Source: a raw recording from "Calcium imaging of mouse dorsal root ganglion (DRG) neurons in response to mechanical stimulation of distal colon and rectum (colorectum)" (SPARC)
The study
The authors keep mouse dorsal root ganglia (DRG) connected to the colorectum ex vivo, in Krebs solution at 32–34°C, and image neurons while the colorectum is stimulated by distension, mucosal shear (20–30 ml/min) and then chemicals, to characterise the afferents and locate them across ganglia.

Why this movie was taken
It is one of many routine recordings, not chosen for what it shows. It shows the S1 ganglion of a male mouse, 22.8 weeks, zymosan group (treatment not detailed). VGLUT2 sensory neurons express GCaMP6f, brighter when calcium rises; only a small share of a ganglion's neurons serve the colon. The stimulus, read from the file name, is mucosal shear; onset times are not recorded. Top: widefield fluorescence, reduced in size. Bottom: the same field aligned, showing each spot's rise over baseline relative to its surroundings (black none, white 4%), lightly smoothed; it hides field-wide changes, and movement, focus shifts or debris can light it up. Rings or crescents appearing when the tissue shifts are probably dust on the optics. The 175 frames (0–34.8 s) are one in 12 of 2100, so brief events can be missed. Scale is unknown; the record's pixel size and frame rate do not fit this file.

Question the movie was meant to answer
Do any neurons in this ganglion change their calcium signal during the recording with mucosal shear, and if so, which, when and for how long?

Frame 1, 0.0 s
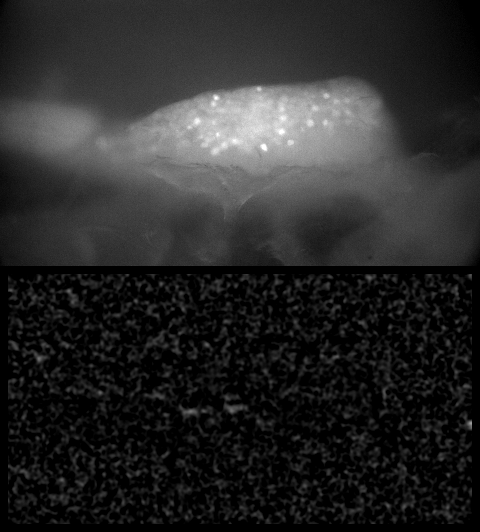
The S1 dorsal root ganglion holds the cell bodies of sensory neurons, each sending one axon branch to the periphery and another to the spinal cord. A few serve the colorectum, and in this preparation those axons remain attached. When fluid shears the mucosa, mechanosensitive endings should depolarise and fire. In DRG neurons generally, spikes that reach the soma open voltage-gated calcium channels, so GCaMP6f brightens within a fraction of a second and fades over roughly a second or longer, building up during a train. The experiment asks which somata receive that traffic. Zymosan can sensitise colonic afferents in other work, but one ganglion cannot test that here.

At this moment the ganglion appears to be at rest. A few dozen rounded somata stand out from a hazy glow of out-of-focus neurons and fibres, while many others are dim or unresolved. Steady brightness alone does not mean firing: it probably mixes indicator expression, depth and resting calcium, and the very brightest cells could be calcium-loaded from dissection damage. The rise-over-baseline map is mostly noise, and its two weak streaks over the lower ganglion are elongated rather than soma-shaped, so slight tissue movement explains them better than activity. No neuron is convincingly responding yet.

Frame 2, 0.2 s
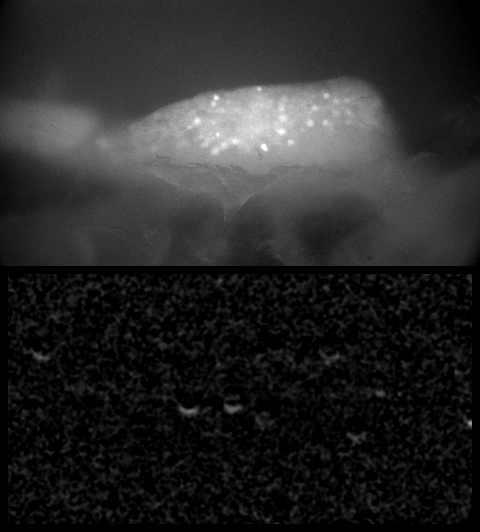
The ganglion still looks quiet: no soma shows a convincing calcium rise over this fifth of a second, and the bright neurons keep much the same relative brightness. The two weak streaks over the lower ganglion have sharpened into shallow arcs, and a similar, fainter arc lies well away from the ganglion, beside the neighbouring tissue. A firing DRG neuron should fill its rounded cell body with GCaMP6f signal, because calcium entering through the membrane spreads through the soma. Matching arcs inside and outside the ganglion instead suggest dust on the optics, seen because the tissue lies in a slightly different place from the one that dominates the baseline. The tissue itself does not measurably move between these two moments, so nothing is pulling on the ganglion now and the sharper arcs are no sign of a stimulus.

Colonic neurons may be silent, unstimulated so far, or out of focus; these frames cannot separate those possibilities.

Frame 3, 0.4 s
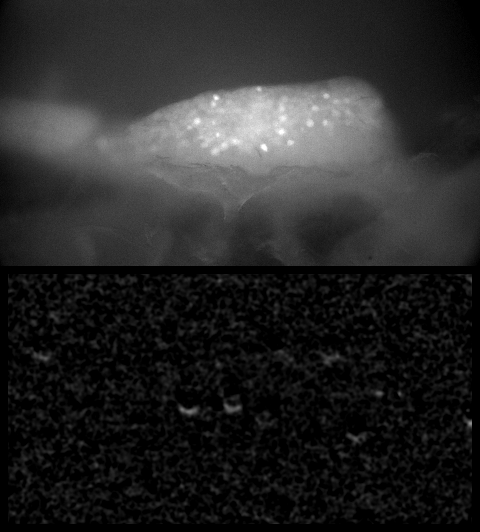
The ganglion remains quiet: no soma brightens convincingly, and the bright neurons keep their relative intensities. The arcs over the lower ganglion and beside the neighbouring tissue barely change in place, shape or strength, so whatever displaced the preparation relative to the baseline appears to be holding rather than progressing. This supports the earlier reading of movement beneath dust.

A faint, irregular patch near the bright somata in the upper part of the ganglion's far end, and two small spots near its margin there, are also carried over from the previous frame. None fills a cell body or grows as calcium should while a neuron fires a sustained train, so they are probably noise or edge effects, though a weak response in a blurred cell cannot be excluded.

With shear onset unknown, this silence may be simply a pre-stimulus baseline and says nothing yet about whether S1 contains shear-sensitive neurons.

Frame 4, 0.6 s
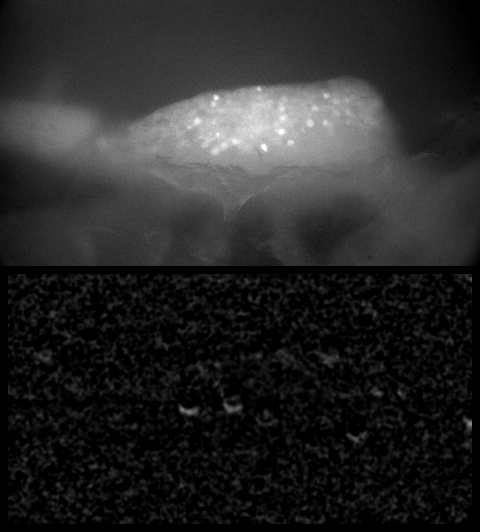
The ganglion's neurons show no new response: no soma gains a rounded calcium signal, and the bright cells keep their relative intensities. The two arcs over the lower ganglion persist almost unchanged, while the fainter one beside the neighbouring tissue weakens slightly, within the noise. A similar V-shaped mark persists in the tissue below the ganglion, where no somata are visible, which again favours a held displacement over neuronal firing.

The faint patch near the bright somata at the upper far end also remains, without filling a cell body or growing. A brief burst would probably have begun to fade by now and an accelerating train should have built up, so neither fits well. Steady firing could hold calcium at a plateau, but an edge effect beside a bright cell is simpler. The neurons' silence still cannot be tied to shear, since its onset is unknown.

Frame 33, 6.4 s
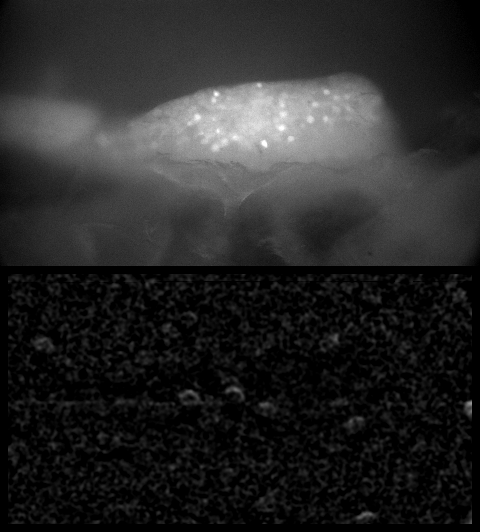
The neurons still show no convincing calcium response; what has begun is mechanical. The ganglion lies still until 5.2 s, then at 5.4 s it and the tissue below jump away from the gut-side bed and are jolted repeatedly, by about half a soma's width at most, while the bright somata keep their arrangement. The dust arcs flip to their opposite edges and partly close into rings, and similar rings appear well outside the ganglion, as expected if tissue passes beneath fixed dust.

The abrupt start fits a stimulus being switched on. The same ganglion jumps at the same moment in another shear recording, so 5.4 s is probably the onset of mucosal flow. Colonic contraction is less likely, since the bath in the same preparation elsewhere contained nifedipine, which should weaken smooth muscle (PMC6513768).

The patch near the upper far-end somata has moved in the aligned map in step with the arcs, whereas a firing soma would stay put, so it is probably optical too. A weak spot at the ganglion's tapered end at 5.2–5.6 s straddles the jump and cannot be separated from it. Brief transients between sampled frames could have been missed.

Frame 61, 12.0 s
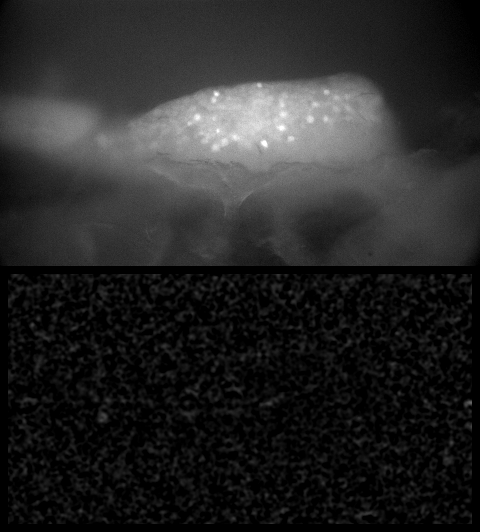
One neuron at the ganglion's tapered end has probably fired twice. A small, compact, roughly soma-sized spot brightens briefly at 9.2–9.6 s by about 2%, returns to its floor, then climbs again from about 10.8 s to a larger peak of 3–4% at 11.4 s and is fading at 12.0 s. The fast rise and slower fall are what a soma shows when spikes let calcium in and pumps and buffers then clear it. In the same preparation elsewhere, single spikes raise GCaMP6f by about 3% and the signal recovers within 1–2 s (PMC6513768), so each rise could be one or a few spikes.

The spot stays at one place on the tissue. The second rise also appears when only moments with the tissue near its resting position are compared, and neighbouring points do not follow it, so jolting alone does not explain it. It lies on the lower flank of a blurred, rounded body that may be its soma, though a deeper cell is possible.

The conspicuous bright neurons show no convincing change, and the far-end patch has faded. The first clear rise comes about 4 s after the jolting began, so a tight response to its onset is unlikely; whether this cell serves the gut is unknown.

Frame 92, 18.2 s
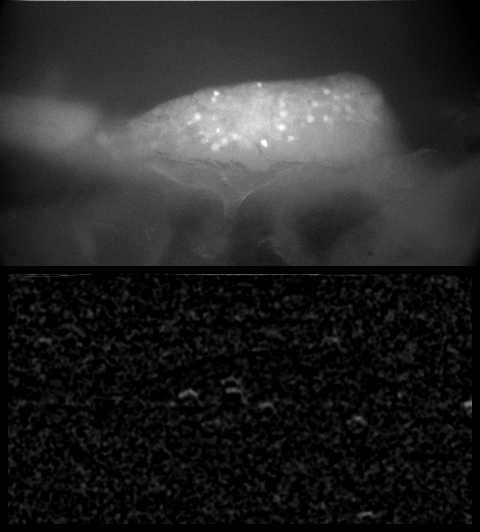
The neuron at the tapered end fires once more and then falls quiet. Its second rise clears by about 13.6 s; a fresh one of about 2% appears at 14.0–14.2 s and fades over about a second, leaving at most a small tail near 15.6 s. From about 16.5 to 18.2 s the site is at its floor. Each rise ends before the next, so the cell is producing sparse, separate bursts or single spikes and not a sustained discharge. Recurrence at one place on the tissue, with the same fast rise and slow decay, argues against passing debris and supports a real neuron.

The conspicuous somata keep their relative brightness. The arcs over the ganglion and surrounding tissue thicken together as the preparation lurches away from the bed and returns within about 0.4 s, which fits a shared mechanical pull rather than separate neurons firing. Jolts continue at much the same strength while the tapered-end cell fires and while it is silent, so individual jolts do not simply drive it. In the bright somata the jolts would mask weak transients, so only large responses are excluded there.

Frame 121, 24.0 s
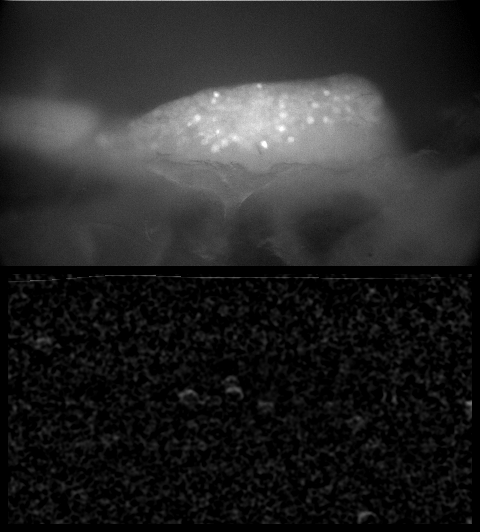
The neuron at the tapered end probably fires twice more, weakly. Its spot returns at 19.6–20.0 s with a rise of 1.5–2%, and again at 22.6–23.2 s with a smaller one that is close to the noise, then sits at its floor by 24.0 s. Intervals of several seconds and unequal sizes suggest irregular, low-rate firing, and rises this small probably reflect a spike or very few.

The conspicuous somata keep their relative brightness through the continuing jolts, and no rounded rise appears at any of them. Two short parallel streaks at the ganglion's far flank come and go between neighbouring moments and trace its steep margin, with adjacent points able to change in opposite directions, so they are probably a strand or edge swaying there. The dust arcs persist inside and outside the ganglion.

About two-thirds of the recording has passed without a sustained response. If the jolting marks the shear flow, a strongly driven, slowly adapting afferent in focus should by now hold its soma's calcium up. None does, so such neurons are either absent from this view, out of focus, or firing too sparsely to register.

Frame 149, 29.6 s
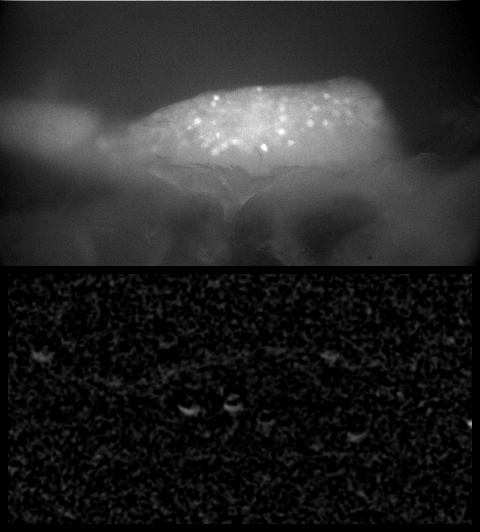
The mechanical drive stops in this interval, and the tapered-end neuron probably fires as it does. The last jolt comes at about 27.0 s; the ganglion is almost back on the bed by 27.4 s and still by 28.6 s, within a hair of where it first lay. So abrupt an end, some 22 s after an equally abrupt start, fits a controlled flow being switched off better than gut contraction.

The tapered-end site, quiet from 24.0 to about 25.8 s, shows a small shoulder near 26.2 s and then a rise of about 2% at 27.2–27.6 s that decays with a time constant of about 1 s and is nearly gone by 29.0 s. It continues to fade after the tissue has stopped, as cleared calcium would. Its coincidence with the end of the movement could be an off response, a chance spike in an irregular cell, or partly displacement.

The conspicuous somata keep their general pattern of brightness. The dust arcs return to their lower edges, and the patch beside the upper far-end somata reappears with the V-shaped mark below the ganglion. These return with the resting position of the tissue, which strengthens the optical explanation over a neuron resuming activity.

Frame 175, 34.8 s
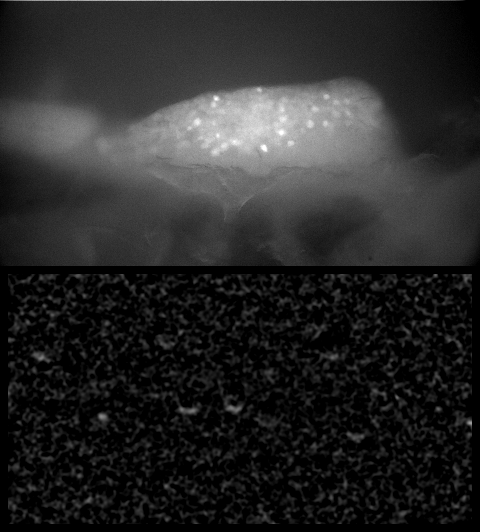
The tapered-end neuron keeps firing after the jolting has ended, and now with still tissue. Its spot rises by about 2% at 30.2–30.8 s, then by about 4% from 32.8 s to a peak at 33.4 s, the largest of the recording. That rise decays with a time constant of about 1 s, leaving the faint spot of 34.2–34.6 s, and a new rise of 3–3.5% begins at 34.8 s as the recording ends. Because the ganglion does not measurably move here, displacement cannot produce these rises. Their fast onset, exponential-like fall and return to one place are the signature of calcium entering a soma with spikes and then being cleared. The active spot lies on the lower flank of a small, blurred, rounded body in the narrow end, which may be the cell itself or one beside it.

The conspicuous somata do not brighten: their signals stay within the same small fluctuation as in the first five seconds, so none shows a delayed or lasting response after the jolting. The arcs and far-end patch remain optical. If the jolting was the shear flow, this neuron's firing outlasts it and does not depend on ongoing flow.

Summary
DRG somata report axonal traffic: spikes reach the soma, calcium enters and GCaMP6f brightens. One neuron at the ganglion's tapered end, on the lower flank of a blurred, rounded body, did this repeatedly. It brightened by about 2–4% with peaks near 9.4, 11.4, 14.2, 19.8, 27.5, 30.4 and 33.4 s, and was rising again at 34.8 s. Weaker rises near 5.4 and 22.8 s are uncertain. The rises fell with a time constant of about 1–1.5 s, and the last three came while the tissue was still, so movement does not explain them. The conspicuous somata showed no visible sustained discharge.

The ganglion was still until 5.2 s, was jolted from 5.4 to about 27 s, then settled almost exactly where it began. Another shear recording of the same ganglion shifts over the same window, so this probably marks the flow. Gut contraction is less likely.

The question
Yes for one neuron, but it is not clearly shear-evoked. It had no clear transient in the 5.2 s before the jolting, four clear and one doubtful during 22 s of it, one as it stopped and three in the rest of the recording; each lasted about 1–2.5 s. The same site also fires before any stimulus in other recordings of this ganglion, near 3 s in another shear run and near 2.4 s in a distension run, so ongoing irregular firing explains it best. Modulation by shear, or an off effect, cannot be judged from so few events.

No conspicuous soma changed convincingly: at rest, before and after the jolts, they fluctuated by about 0.4%. During the jolts, movement could hide small responses in the sharpest cells. With one frame in 12 kept and many neurons out of focus, shear-sensitive neurons in this ganglion are not excluded. They would be few: of 791 colorectal afferents mapped elsewhere, 8.3% lay in S1, and a fifth of those were mucosal (PMC6513768).

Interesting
1. The tapered-end neuron is active with and without gut stimulation. Axons cut in dissection, zymosan sensitisation or intrinsic spontaneous firing could each drive it; the movie does not say which, nor whether it serves the colon. Confidence that it is a firing neuron is high, but its exact soma is less certain. Extract its trace from all 2100 frames, record a long baseline, then silence the gut nerve and add tetrodotoxin.

2. Some 22 s of repeated jolts evoked no visible sustained calcium rise in the bright somata. These cell bodies and nearby axons may tolerate this strain, which would help separate gut-evoked firing from traction. Confidence is moderate for large responses and low for single spikes. Move the ganglion equally without flow while recording spikes.

3. A few dozen somata stayed much brighter than their neighbours without signalling, while the one active cell is dim and blurred. Brightness here is a poor guide to activity. The bright cells may express more indicator, lie shallower or hold high resting calcium, perhaps after injury. The steadiness is clear; the cause is a guess. Compare with a calcium-insensitive marker, a viability dye and a final high-potassium challenge.

